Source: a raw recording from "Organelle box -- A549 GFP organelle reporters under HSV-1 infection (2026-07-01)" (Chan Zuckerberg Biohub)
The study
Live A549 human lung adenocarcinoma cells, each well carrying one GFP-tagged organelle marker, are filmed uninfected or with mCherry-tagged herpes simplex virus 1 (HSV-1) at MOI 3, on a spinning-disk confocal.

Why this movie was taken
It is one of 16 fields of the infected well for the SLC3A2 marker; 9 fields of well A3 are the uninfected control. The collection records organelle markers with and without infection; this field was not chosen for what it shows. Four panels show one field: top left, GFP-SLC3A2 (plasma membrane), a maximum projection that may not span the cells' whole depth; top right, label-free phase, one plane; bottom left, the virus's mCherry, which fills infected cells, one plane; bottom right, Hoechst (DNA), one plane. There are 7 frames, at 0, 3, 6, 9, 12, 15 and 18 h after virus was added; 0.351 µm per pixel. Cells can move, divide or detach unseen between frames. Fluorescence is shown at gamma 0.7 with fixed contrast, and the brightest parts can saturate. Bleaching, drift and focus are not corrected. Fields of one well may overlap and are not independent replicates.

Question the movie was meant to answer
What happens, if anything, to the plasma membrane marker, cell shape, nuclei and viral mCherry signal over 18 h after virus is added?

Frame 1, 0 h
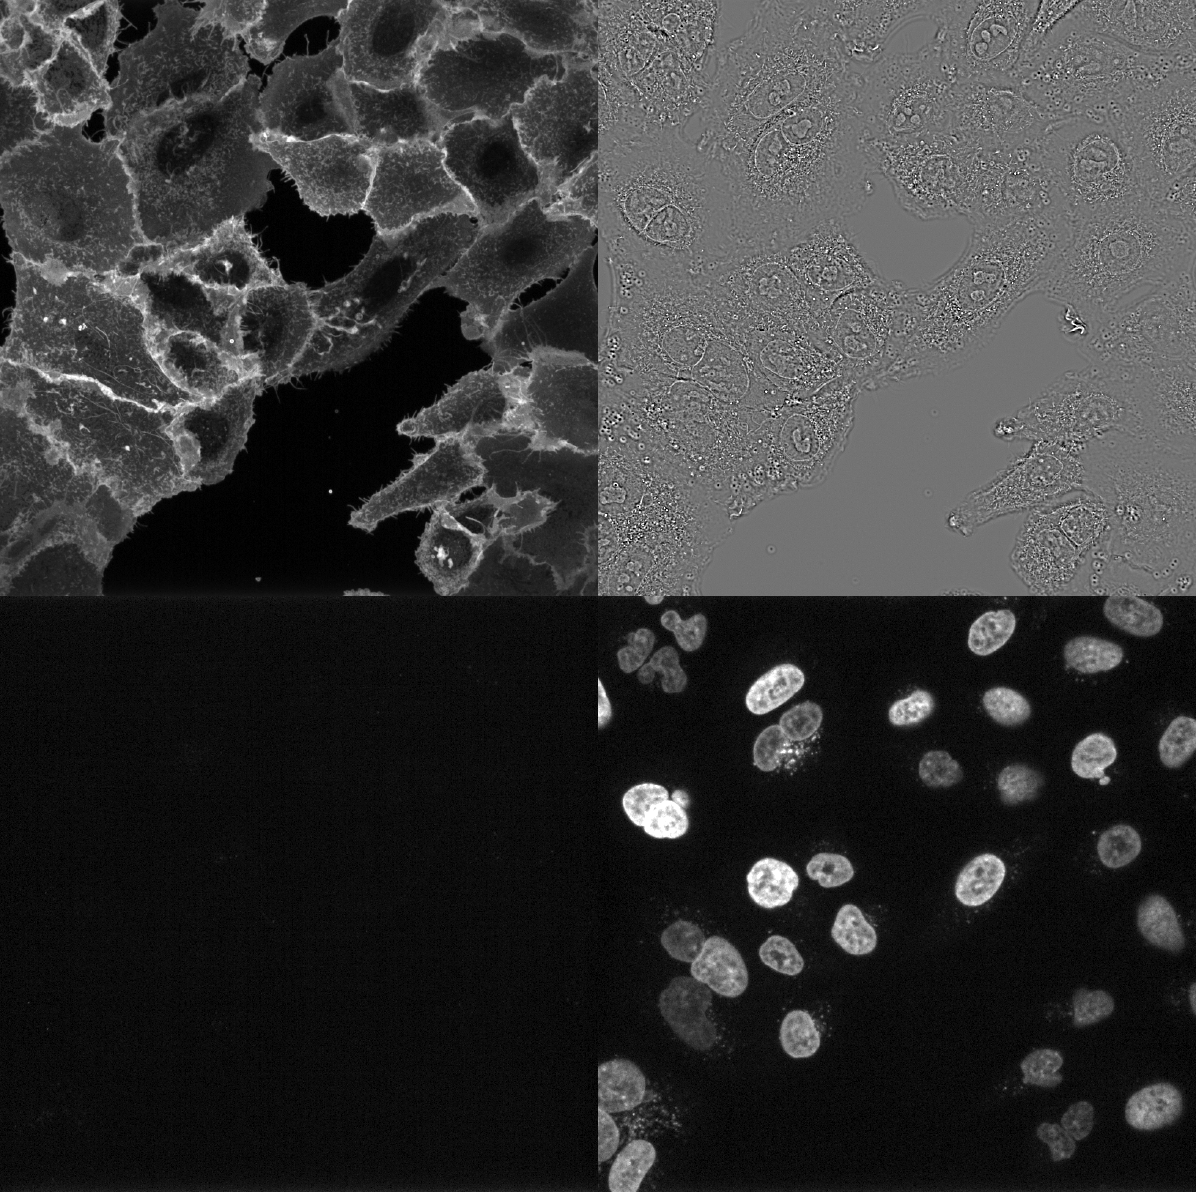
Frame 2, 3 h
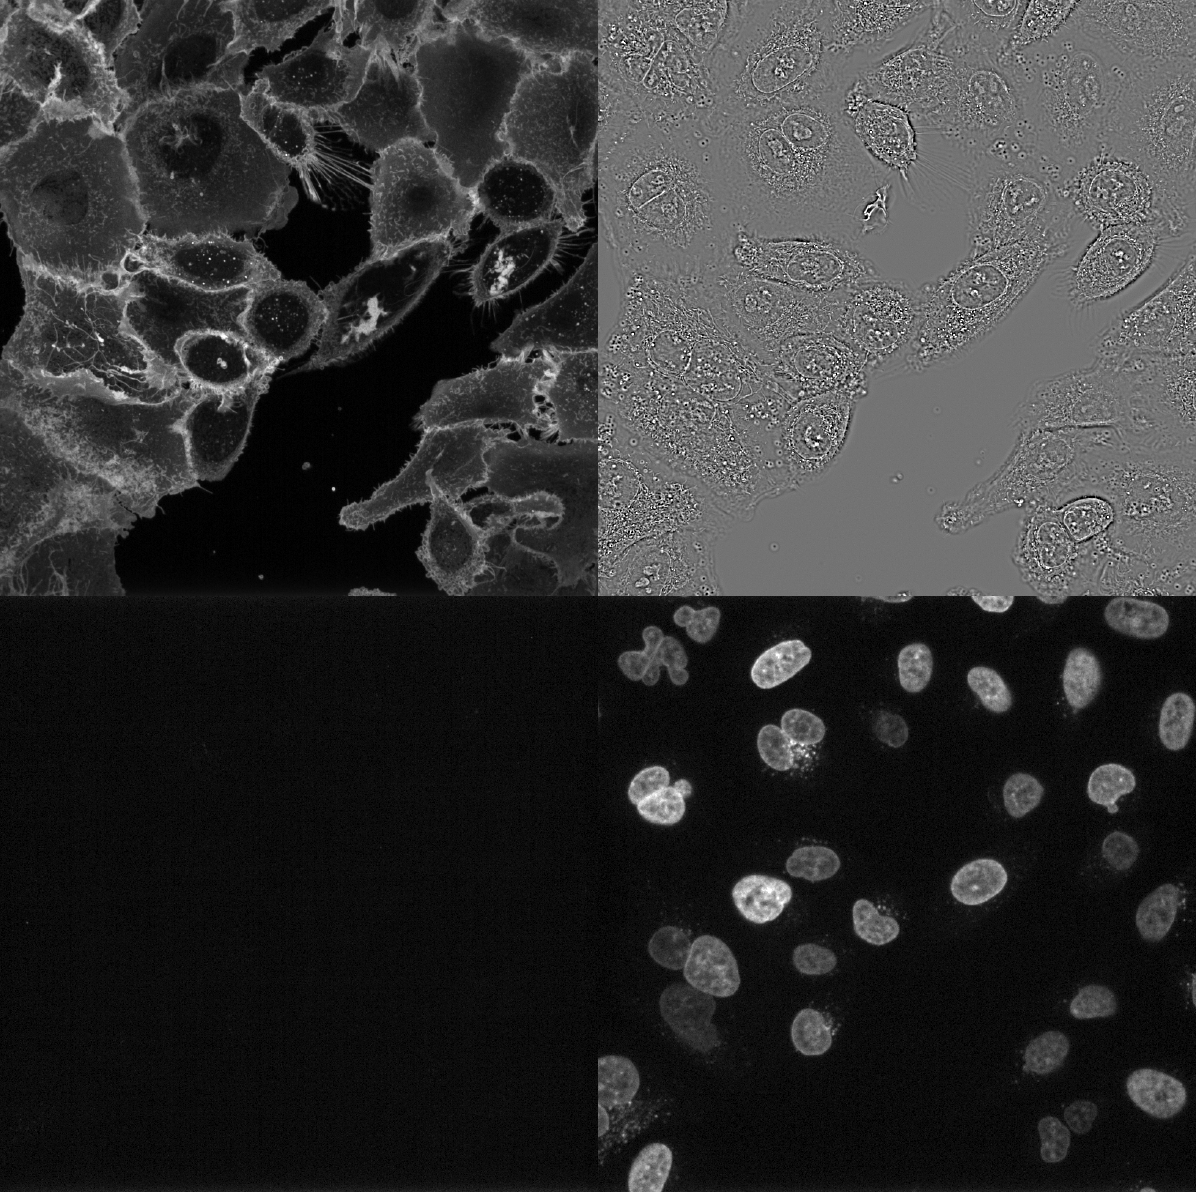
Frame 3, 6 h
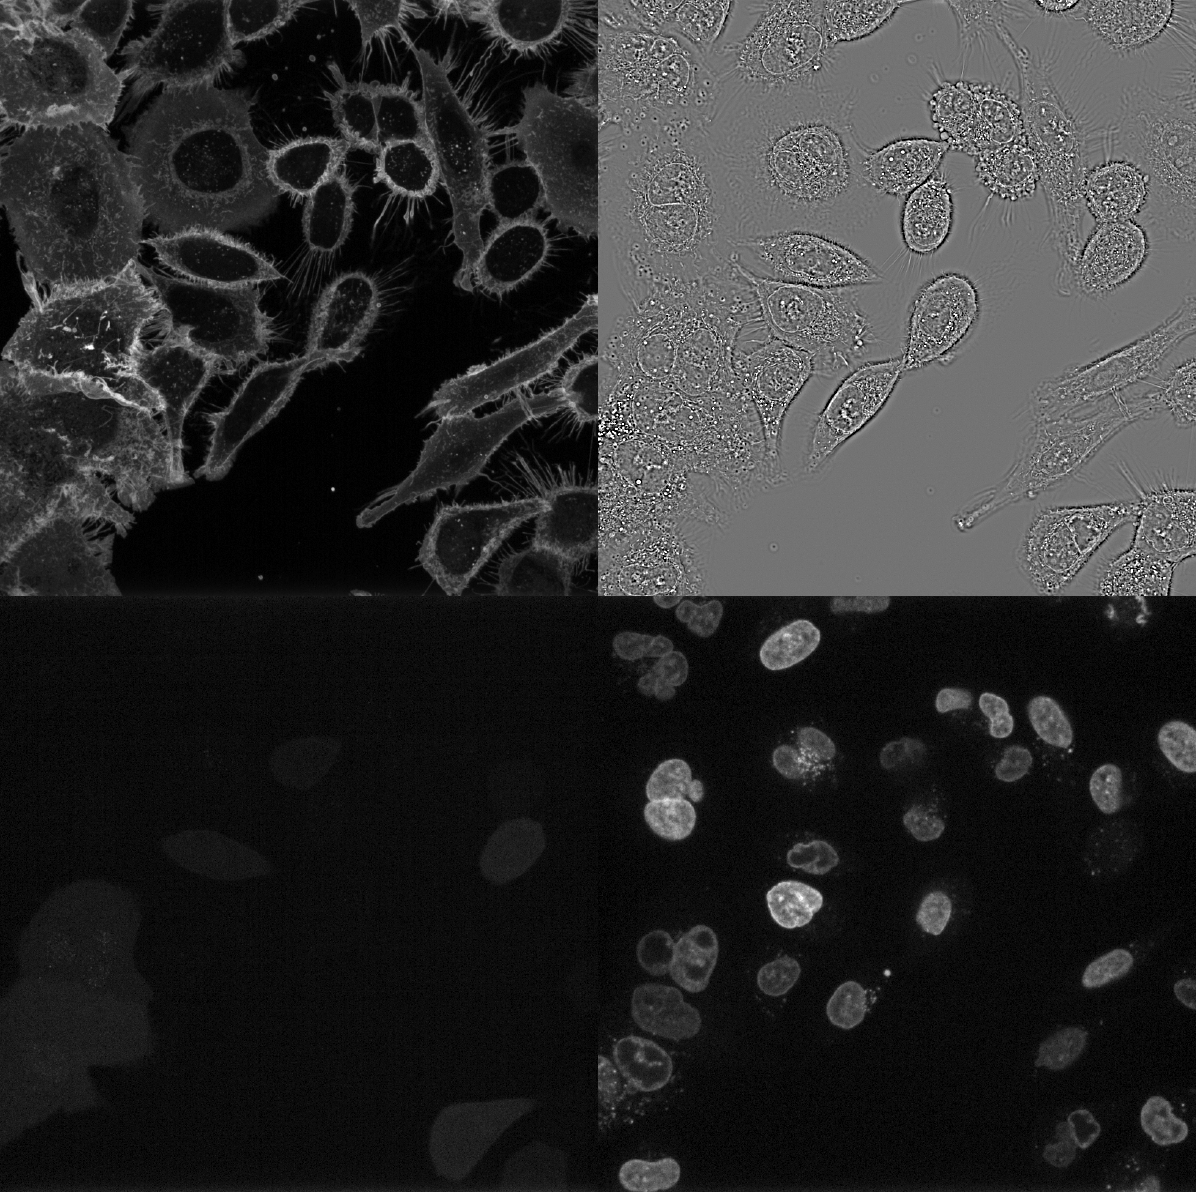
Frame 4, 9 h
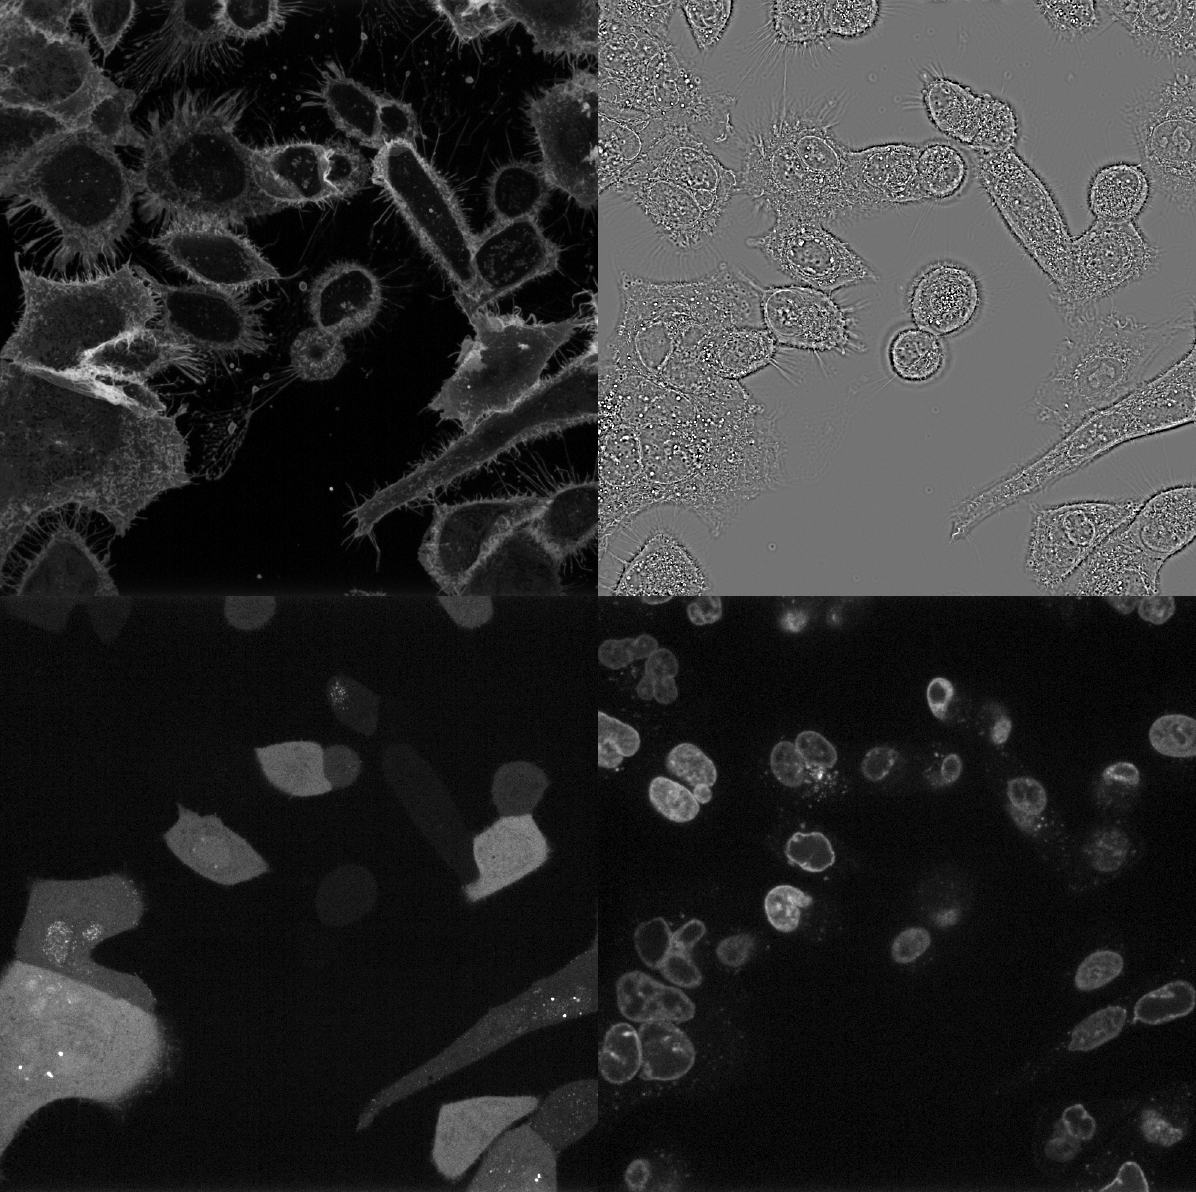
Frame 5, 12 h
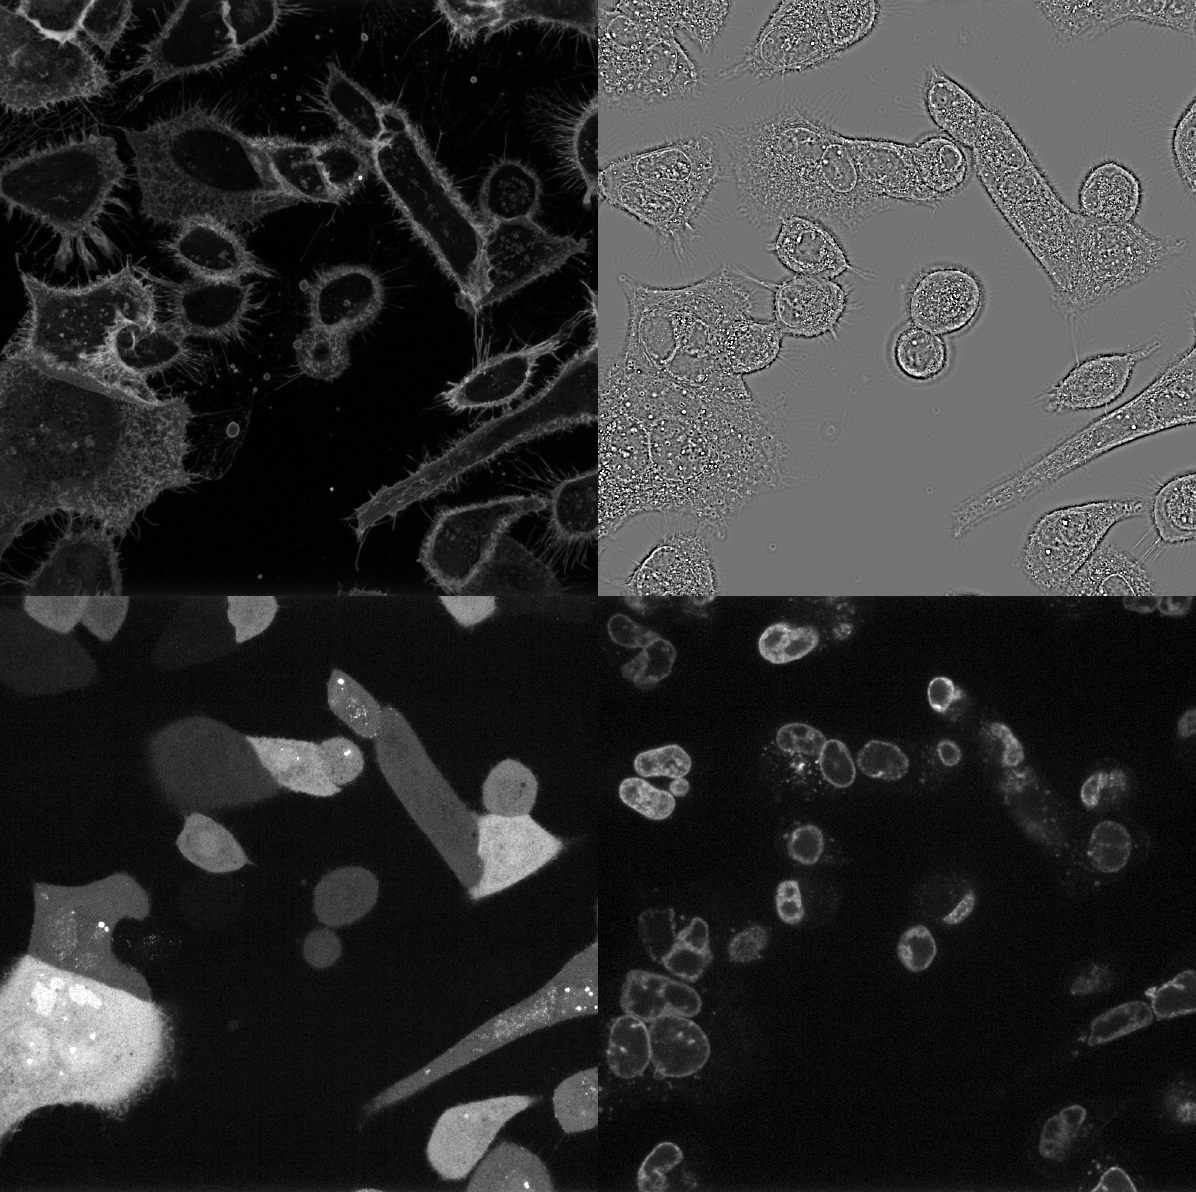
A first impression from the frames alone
Loss of spreading does not track viral reporter level. The gap-side pair rounds up and leaves an SLC3A2 footprint while nearly dark in mCherry, and turns on only by 12 h. The giant cell is among the first positive and becomes the brightest, yet stays mostly spread. Uninfected fields fill in, so the retraction goes with infection at the population level. Retraction may come from incoming virion proteins, early genes expressed before the tagged protein, or signals from neighbours. The giant cell's spreading may instead depend on its size or fused state.

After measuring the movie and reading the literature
Cells shrink before the viral reporter is visible
In one herpes-infected well of lung cells, 39 of 73 cells without a visible red viral reporter were already unusually small 6 hours after virus was added, while one fused giant cell became very bright yet stayed spread, so the red signal alone does not show when cell shape changes; the cause was not tested.

What this record cannot test comes first: there is no inactivated virus, conditioned medium or viral protein stain, so the cause of retraction is open, and there is one well per condition.

The observation holds in part. Both cells of the gap-side pair are at mCherry background at 6 h, when retraction is under way. At 9 h both are rounded and the lower one has left SLC3A2-positive tracks, but only that one is still nearly dark; its partner is weakly positive. Both are clearly positive at 12 h, when the lower nucleus first shows a cleared centre. The giant cell, a single case, is among the first positive, becomes the brightest and keeps a large footprint. Borders vanish and several nuclei come to share one mCherry compartment, so it is a fused and unequal comparator.

Small dark cells are common in this well. Covered area falls in 4 of 4 infected fields and rises in 2 of 2 controls. At 6 h, 39 of 73 mCherry-negative infected-well cells fall below the control 10th percentile of area; medians are 404 against 892 um2. The other 34 of 73 are within the control range. At least one cell in B_3_8, followed by eye, is round and dark at 6 h and positive at 9 h.

The likely reading is a lag between early shape change and visible reporter, not independence of shape from infection. Dark segmented cells fall from 73 to 2 by 18 h as positive ones rise. The fate of each small dark cell was not counted. Smaller dark cells light up sooner between 3 and 6 h (p=0.017, 60 links); between 6 and 9 h this is only a trend (p=0.06, 44 links, 21 still dark) and between 9 and 12 h it is absent by group (p=0.97, 22 links). The 6 h same-frame correlation is weak but not zero (rho -0.25, p=0.016).

The GFP projection, falling GFP brightness and mask gaps can exaggerate the area difference, and a one-plane mCherry slice can hide dim signal. Moving edges and retraction fibres argue that the shape change is real.

Unequal reporter onset of over 3 h is known (PMC5671993), and reporter and rounding have been uncoupled in a VP22-null virus, in the other order (PMC10317221). What is left is the count in this well: a useful caution about using reporter brightness as a clock, with modest novelty.

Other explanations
1. Neighbour or medium signal retracts cells before they are infected (about 0.2). For: dark cells retract widely, and 21 of 44 linked dark cells at 6 h are still dark at 9 h. Against: nearly all segmented cells are positive by 15-18 h. Needs conditioned medium.
2. Incoming virion proteins without new viral expression (about 0.1, a form of the best explanation). For: area already lower at 3 h (585 against 788 um2, p=0.012). Against: the main loss is at 3-9 h. Needs inactivated virus.
3. Imaging or processing cause of the area difference (about 0.07). The GFP projection may miss cell tops, dimmer GFP and hollow interiors open gaps in the mask (visible), and this lowers area in infected fields; a one-plane mCherry slice may miss dim signal. Against: edges move and leave fibres, and phase shows rounding by eye. It can affect the size, less likely the sign.
4. Well or inoculum effect (about 0.08): one well per condition, cannot be excluded.
5. Mitotic rounding: the pair's nuclei are not condensed and the cells stay rounded for 9 h; rejected for these two.

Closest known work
Nearest opened: PMC5671993 (passages): single-cell mCherry onset varies by more than 3 h at MOI 5 in Vero cells; same unequal reporter timing, but no link to shape in the passages read. PMC10317221 (opened, passages): VP22-null virus gives GFP-positive fibroblasts without rounding, so reporter and rounding can be uncoupled, in the opposite order and in a mutant. PMC5215335 (opened, passages): wild-type HSV-1 keeps focal adhesions at 8 h in fibroblasts; cells lacking pUL7-pUL51 round faster. PMC6249643 (opened, passages): HSV-1-GFP in HeLa, cytopathic effect from 8-10 h. PMC2882321 (opened, passages): ICP0 dismantles microtubules and reaches the cytoplasm by about 5 h; candidate cause, untested here. PMC10385634 (not opened, abstract only): ICP4-linked Rap1b activation early in infection. Left as new: only the count of small, reporter-dark A549 cells at 6 h in this well.

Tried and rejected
Hoechst rim/centre ratio as a sign of viral nuclear remodelling failed its positive check (positive cells 0.10, controls 0.06 at 6 h; -0.02 and 0.03 at 9 h) and is not used. GFP over the nucleus agreed with area (30 negative, 53 control at 6 h) but depends on projection depth. Measurements against the reading: in the main field at 6 h, negative cells (316, n=9) are smaller than positive ones (442, n=7), opposite to a simple dose effect; area change from 6 to 9 h correlates positively with 9 h mCherry (rho 0.44, p=0.001, n=52), which fits earlier shrinkage, fusion or segmentation error, not separated; area predicts onset significantly only from 3 to 6 h. At 15 and 18 h the negative-control area comparison is not significant (n=3 and 2). First image script failed on a missing module.

